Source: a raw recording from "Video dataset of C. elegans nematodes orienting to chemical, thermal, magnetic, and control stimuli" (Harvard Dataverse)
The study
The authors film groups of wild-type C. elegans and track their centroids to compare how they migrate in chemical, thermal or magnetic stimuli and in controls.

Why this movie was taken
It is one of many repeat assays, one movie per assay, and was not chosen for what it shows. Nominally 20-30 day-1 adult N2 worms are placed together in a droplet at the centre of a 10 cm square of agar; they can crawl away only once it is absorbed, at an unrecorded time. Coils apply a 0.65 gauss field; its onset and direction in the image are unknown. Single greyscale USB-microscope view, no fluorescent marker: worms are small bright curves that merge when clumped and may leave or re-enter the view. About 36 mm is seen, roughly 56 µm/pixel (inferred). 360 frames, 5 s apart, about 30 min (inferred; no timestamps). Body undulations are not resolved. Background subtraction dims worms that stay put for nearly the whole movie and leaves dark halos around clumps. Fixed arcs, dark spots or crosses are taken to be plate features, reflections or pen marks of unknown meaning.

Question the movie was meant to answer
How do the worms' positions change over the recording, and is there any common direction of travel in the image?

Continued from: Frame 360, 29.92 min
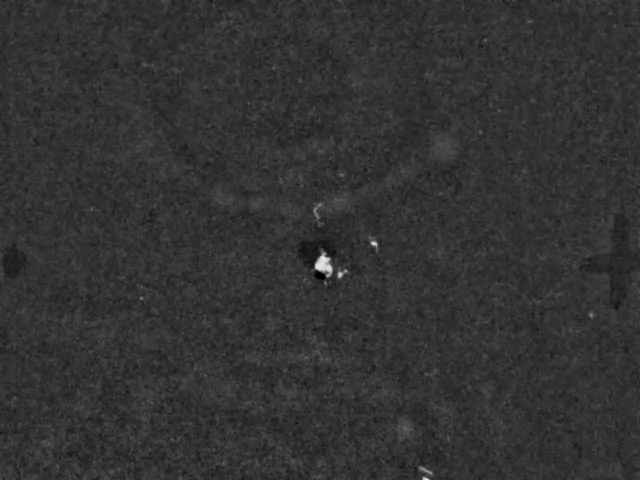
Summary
This small group of adult C. elegans crawls by body-wall muscle bending, while sensory and premotor circuits presumably set the mix of runs and turns. The worms split into a local cluster and a few roamers. At first they were partly dispersed, and the freest ran at up to about 0.35 mm/s (0.33-1.33 min). Neighbours crawled into the probable droplet site, so by 4.92 min most visible worms were clumped. The clump then opened, splayed and repacked without dispersing. Brief separations (5.50-6.67 min) gave way to clearer departures: one worm left by active crawling (12.50-13.75 min), and another stretched out of the clump and made a sustained run (15.83-17.50 min). From about 19 min, worms near the clump mostly visited, swapped and rejoined: a visitor probably brushed past (19.17-19.59 min), a member came out as a neighbour went in (24.00-24.50 min), and a worm that left at 27.25 min looped back and then circled the group (28.50-29.42 min). Distant worms alternated runs with reorientation and often crossed the view's boundary. The turning resembles local search off food, but in other work that phase gives way to longer runs after about 15 min (PMC4358340), so a cluster still present at 29.92 min probably needs residual liquid, mutual contact or a local cue as well.

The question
The movie answers the question partly. Positions changed from a loose scatter (0.00 min) to a persistent clump (4.92, 20.00 and 29.92 min) with a few roamers. No sustained common heading emerged: a brief agreement at 0.67 min broke up by 1.33 min, near-opposite runs followed at 2.75-3.33 min, and inward, circling and outward travel coexisted at 17.50-20.00 min. Pooled over the recording, the 5 s steps of worms outside the clump nearly cancel (mean vector length about 0.03, against 0.95 in the brief agreement). Long excursions did fall mostly on the cross side and toward the lower edge, but within that region headings were mixed and the same few animals may recur. Off-view travel is unmeasured, and unknown field timing and direction leave magnetic sensitivity untested.

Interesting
First, the clump grew by active arrival and retained most members (1.33-4.92 min), although N2 aggregates little on food (PMC3527333). Central clumps also lasted through two recordings with the field cancelled, so the applied field is not needed for retention. A wet patch, contact-induced turning or an attractive cue could explain it. I am confident of the retention, not its cause. Filming worms on dry, pre-wetted and worm-conditioned spots would separate these.

Second, one worm above the clump bent and crawled until about 4.7 min, then stayed almost still until about 20.3 min, shifted slightly, and curled and uncurled between 24.67 and 27.75 min. It may have been quiescent, injured or stuck. I am confident it was alive. Higher-resolution filming with a gentle touch could test responsiveness.

Third, roamers used the lower-edge half of the view far more than the opposite half (compare 2.50, 4.92 and 20.00 min): about 95% of moving positions more than 5 mm from the clump, against 63-77% in three other recordings. This could reflect agar tilt, humidity or temperature gradients, or just a few animals sampled repeatedly. My confidence in a real bias is low. Rotating the plate, with the field off and on, and tracking marked individuals would test it.

